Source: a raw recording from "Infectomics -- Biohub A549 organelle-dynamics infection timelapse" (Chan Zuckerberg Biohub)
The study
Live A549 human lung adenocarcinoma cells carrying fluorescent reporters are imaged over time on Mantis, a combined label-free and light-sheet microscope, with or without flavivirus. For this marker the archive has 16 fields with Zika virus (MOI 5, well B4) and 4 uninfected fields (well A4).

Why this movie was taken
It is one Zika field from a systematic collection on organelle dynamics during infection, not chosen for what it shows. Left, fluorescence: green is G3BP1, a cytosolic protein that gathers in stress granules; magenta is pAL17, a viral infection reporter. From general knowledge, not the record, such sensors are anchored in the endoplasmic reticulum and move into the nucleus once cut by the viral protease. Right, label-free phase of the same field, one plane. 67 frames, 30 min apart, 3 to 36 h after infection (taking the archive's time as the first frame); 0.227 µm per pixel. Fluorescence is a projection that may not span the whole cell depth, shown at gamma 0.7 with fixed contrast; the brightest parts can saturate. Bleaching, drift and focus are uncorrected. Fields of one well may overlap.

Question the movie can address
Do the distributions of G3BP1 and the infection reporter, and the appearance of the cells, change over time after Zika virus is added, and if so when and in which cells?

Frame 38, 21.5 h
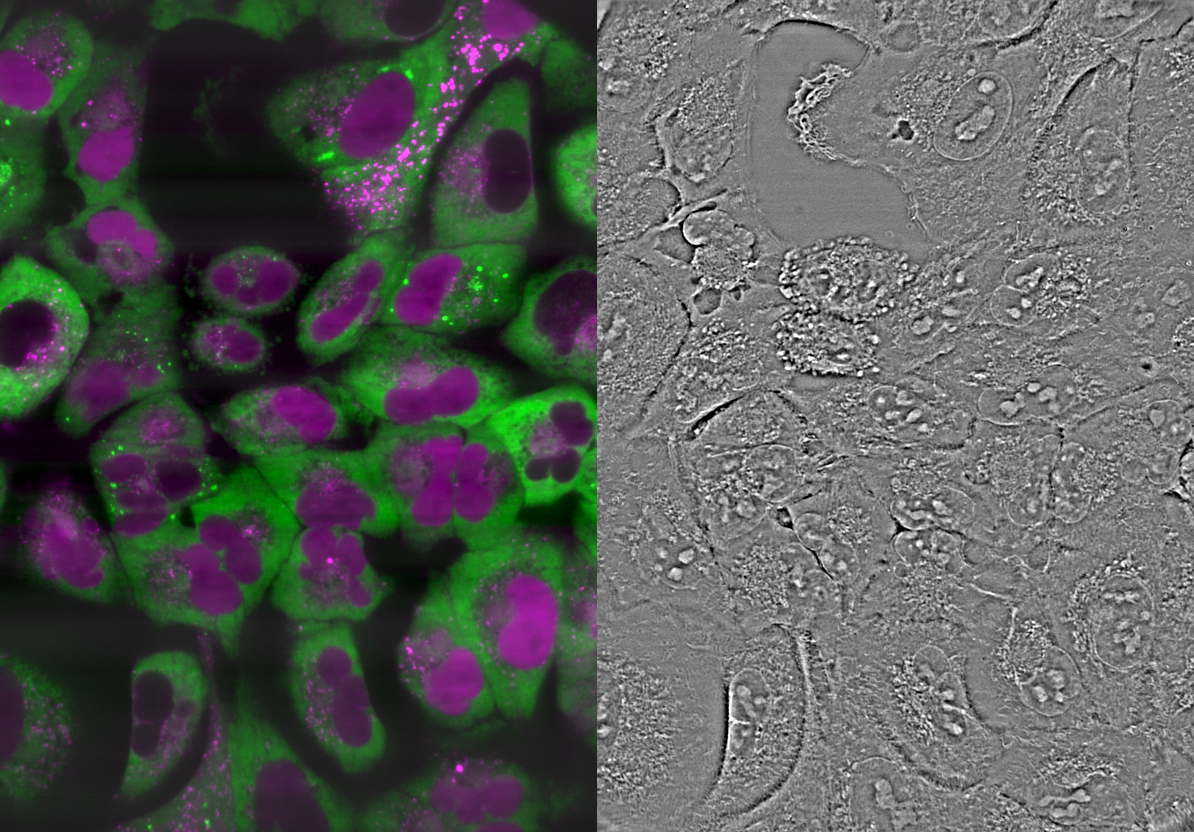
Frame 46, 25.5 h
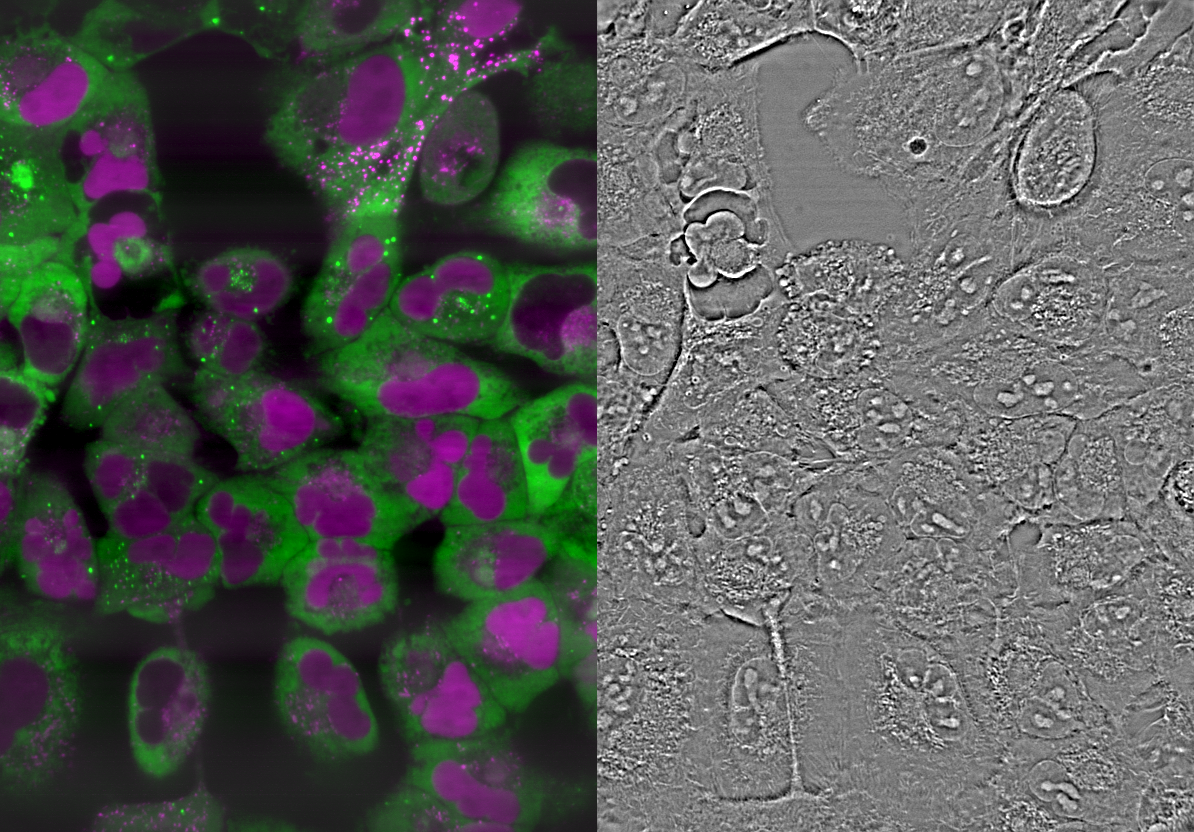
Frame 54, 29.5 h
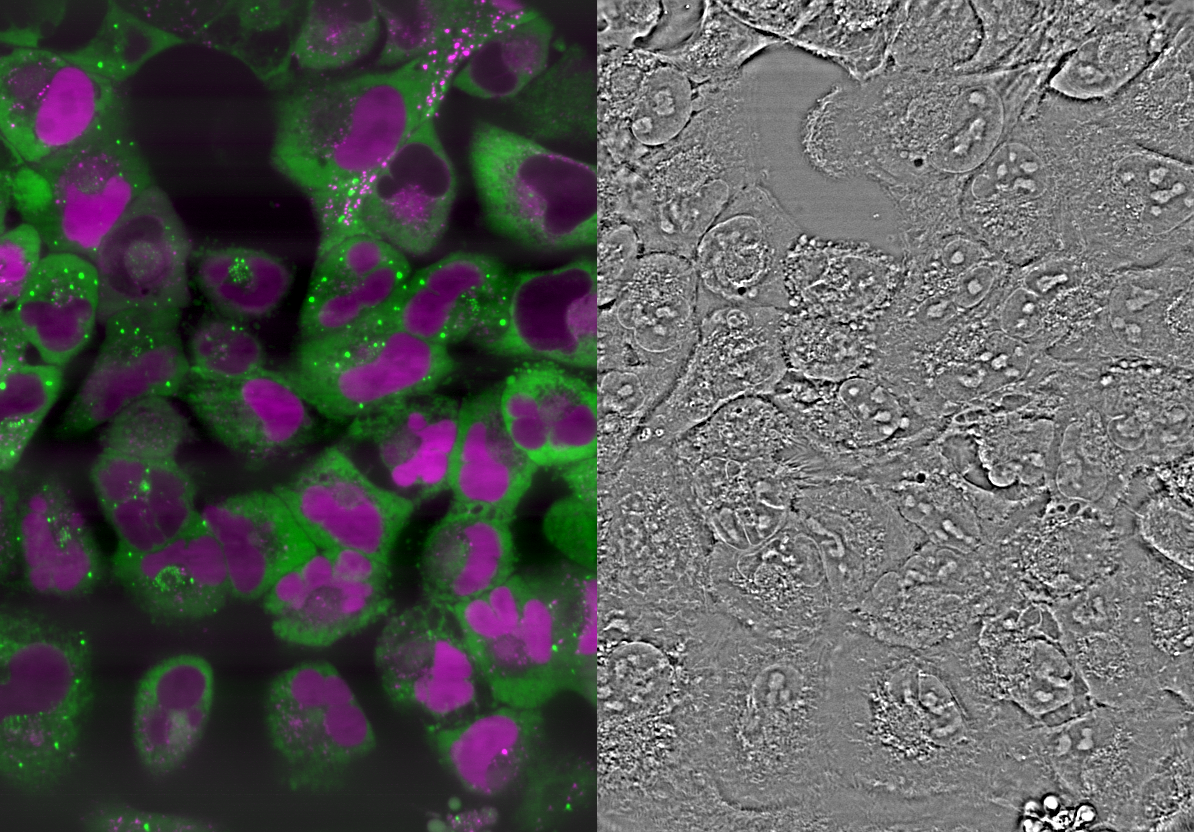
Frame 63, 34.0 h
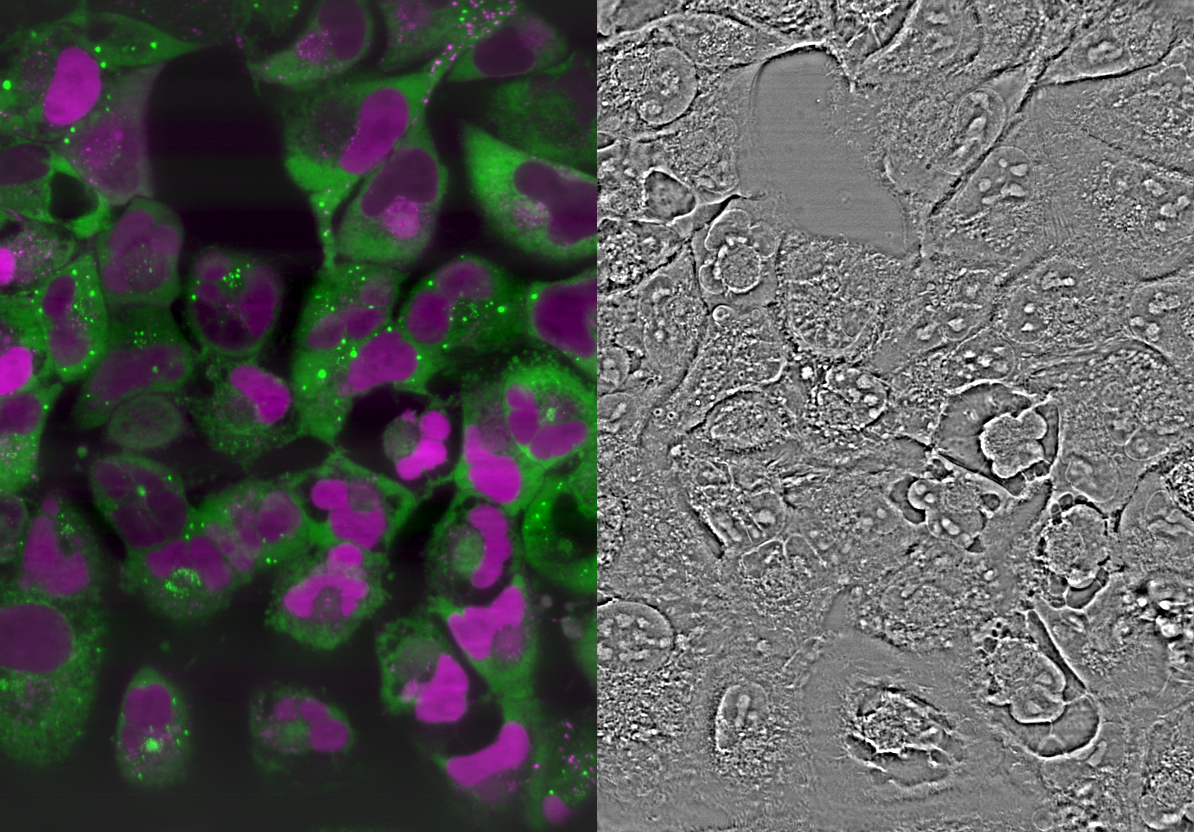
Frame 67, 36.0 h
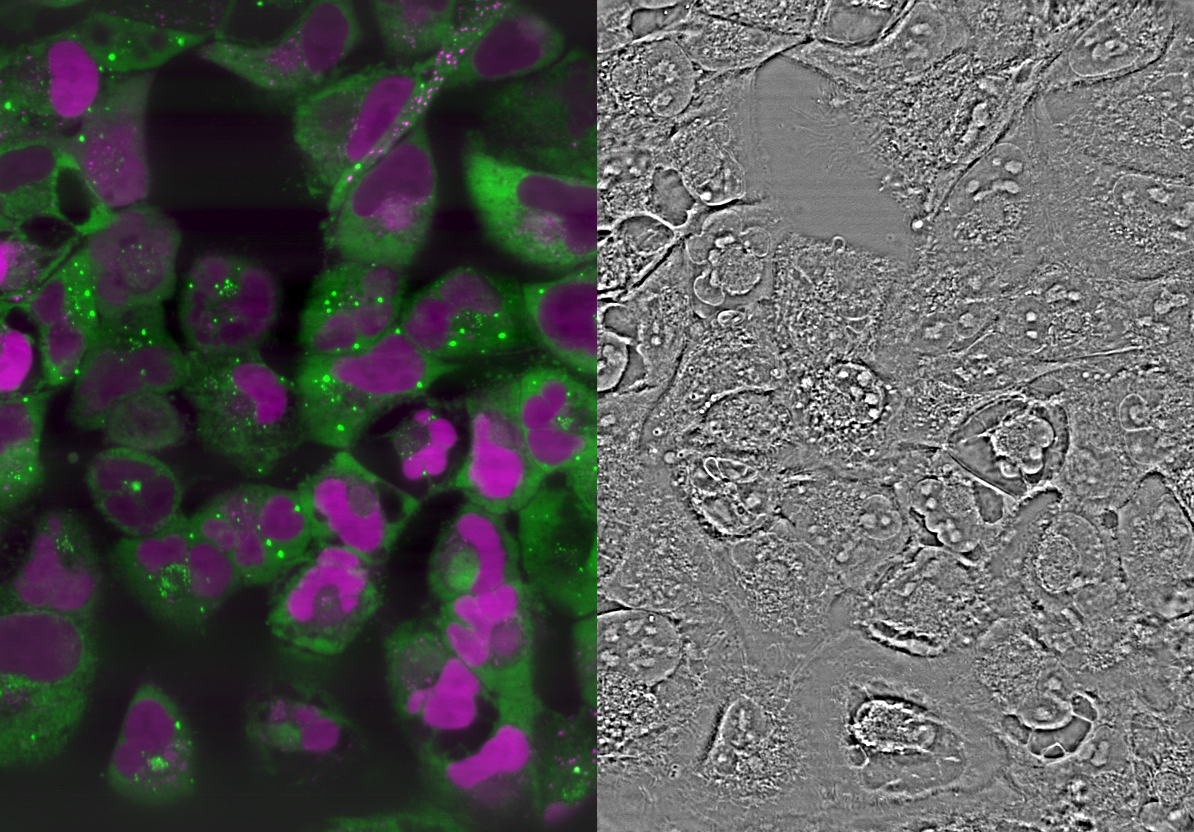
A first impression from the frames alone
Smooth round inclusions persist for hours, indent the nucleus and change their G3BP1 content. Each cell has one smooth round body against a curved or lobed nucleus that is rich in pAL17. The left daughter's body begins as a hazy patch near 21.5 h, becomes well defined and G3BP1-containing by about 31 h, and fades in G3BP1 by 36 h. The crescent cell's body enlarges from 28 h and remains G3BP1-positive at 36 h. The lower sister's loses G3BP1 at about the time its nucleus leaks. Flavivirus replication compartments gather near nuclei in other work, but the compact, droplet-like outline and changing content also allow an aggresome or a G3BP1-rich condensate.

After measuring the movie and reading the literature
Zika bodies denting nuclei hold G3BP1
In Zika-infected lung cells, a round body that is probably the virus's known replication factory sits in a dent of the nucleus for hours, and in 4 of 10 followed bodies the stress-granule protein G3BP1 inside it changed within about an hour from smooth or ring-like to small dots.

Identity of the body, cause of the G3BP1 change and RNA content could not be tested: there is no factory marker. Cells were chosen by eye, and the automatic detector failed its control.

What is seen is clear. Late in Zika infection, a single round body sits beside or in a dent of the nucleus, which is bright with cleaved reporter. I followed ten such bodies, seven in this movie and three in two other fields of the same well. I saw none in two uninfected fields, though many uninfected nuclei are lobed, so nuclear shape alone proves nothing.

The first reader's cells hold up with corrections. The lower sister begins as a G3BP1 ring with a dim core and fills to a disc (0.13 to 0.42). The crescent body is visible earlier than stated, brightens, and stays smooth; enlargement could not be measured. The left daughter's G3BP1 does not fade but halves in one frame at 35.5 h. Its body never exceeds the cell's earlier cytosol, so vacuolation of the surroundings explains part of its contrast.

The body is very probably the Zika viroplasm: compact, toroidal or spherical, next to a bean-shaped nucleus (PMC8699624), with G3BP1 at replication sites (PMC6613768). In A549 it has aggresome features, so the two names need not compete. That much is known.

Less expected, in 4 of 10 bodies smooth or ring-like G3BP1 became small dots within the same outline over one or two frames. Six did not. One is in another field, where granules also appear elsewhere in the cell at that step, while the nucleus keeps its reporter. This favours a cell-wide granule response that also reaches G3BP1 in the body over mere leakage. In both upper-left sisters the vacuoles collapse at the step, and in one the nucleus loses reporter.

Several measurements go against it. Absolute fine texture did not rise at the fall, so dots may be unmasked rather than formed. The dot counter rose in three bodies but could not separate ring from dots in the fourth. Granules outside the body did not clearly increase in two of four. Non-switching bodies had single-step falls to x0.65-0.86, so brightness alone is not diagnostic.

The projection may miss depth, and cells flatten as vacuoles collapse; dots above the body, or a focus shift, could add to the effect. Three separate times, unchanged neighbours in the main movie and persistence for hours make this unlikely to be all of it. Excerpting is not the cause: all frames were used. With one infected well, it is a lead. Blind scoring of all fields, with an ER-lumen or NS3 marker and viral RNA, would decide it.

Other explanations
1. Aggresome: about 30% as a description and not exclusive, since the ZIKV cluster in A549 is reported to be aggresome-like. Needs vimentin/HDAC6; cannot be run.
2. One giant G3BP1 condensate: about 5%. Against: granular phase, outline seen before it is G3BP1-rich, ring form.
3. Ordinary pericentrosomal cytoplasm set off by vacuoles and lobed nuclei: about 10%. Against: no sharply bounded body seen in two uninfected fields.
4. For the switch, release of soluble G3BP1 as membranes fail, unmasking older dots: about 30%. For: vacuoles collapse at the step in both sisters, nucleus loses reporter in 1 of 4 at that step, texture does not rise. Against: the nucleus keeps its reporter in 3 of 4, and in the ring cell green recovers to 0.20.
5. Focus, projection or tracking change: about 15%. Against: three separate times, surrounding cells x1.00-1.09 at the main-movie steps I measured for lower, and left, and dots persist for hours. For: the projection may miss depth and cells flatten as vacuoles collapse.
6. Dots are RNase L bodies, not stress granules: open; wild-type A549 are said to make these in response to dsRNA.

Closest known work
Nearest: PMC8699624 (opened). Same: one compact toroidal or spherical body beside a bean-shaped nucleus in ZIKV infection. Differs: SNB19, ER and viral markers, mostly fixed; no G3BP1 passage returned. This accounts for the first reader's main finding.
PMC6613768 (opened). Same: G3BP1 at ZIKV replication sites. Differs: Huh7, fixed at one day, no time course.
PMC10830107 (opened). Same: A549, ZIKV, G3BP1; 10% of ZIKV-infected cells with stress granules at 24 h; abstract links G3BP1-dependent RNA condensation to disrupted replication organelles. Differs: passages read are fixed-cell and use drugs to limit initiation; no live change of a single factory.
PMC13288479 (opened). A549 ZIKV clusters with aggresome features; G3BP1 shown for West Nile.
PMC10754076 (opened). Live ZIKV compartments merging beside the nucleus; no G3BP1 in passages read.
PMC13517270 (opened). NS3 alone builds a similar body.
PMC9640912 (opened). Same kind of protease reporter.
PMC12968617 (abstract only). Vimentin cage.
LEFT AS NEW: only the live sequence of smooth or ring G3BP1 turning into dots within the body, in 4 of 10 followed.

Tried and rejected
- Automatic disc detector: 392-446 candidates per movie, mostly cytosol wedges, missed crescent and lower-sister bodies among top hits; not used.
- Half-maximum area: unstable; no enlargement claim.
- My first reading, that texture (SD/mean) rises at the switch, was partly an effect of the falling mean; absolute texture did not rise at the step.
- My first reading, simple leakage at cell failure, was weakened by the ring cell in 003000, whose nucleus and cytosol stay largely intact.
- Saturation and bleaching: below 0.1% saturated and field-median green steady from 19.5 h; rejected as cause.
- Focus or projection: made unlikely, not excluded.
- Images are reduced 8-bit, gamma-coded video; linearised values are relative.

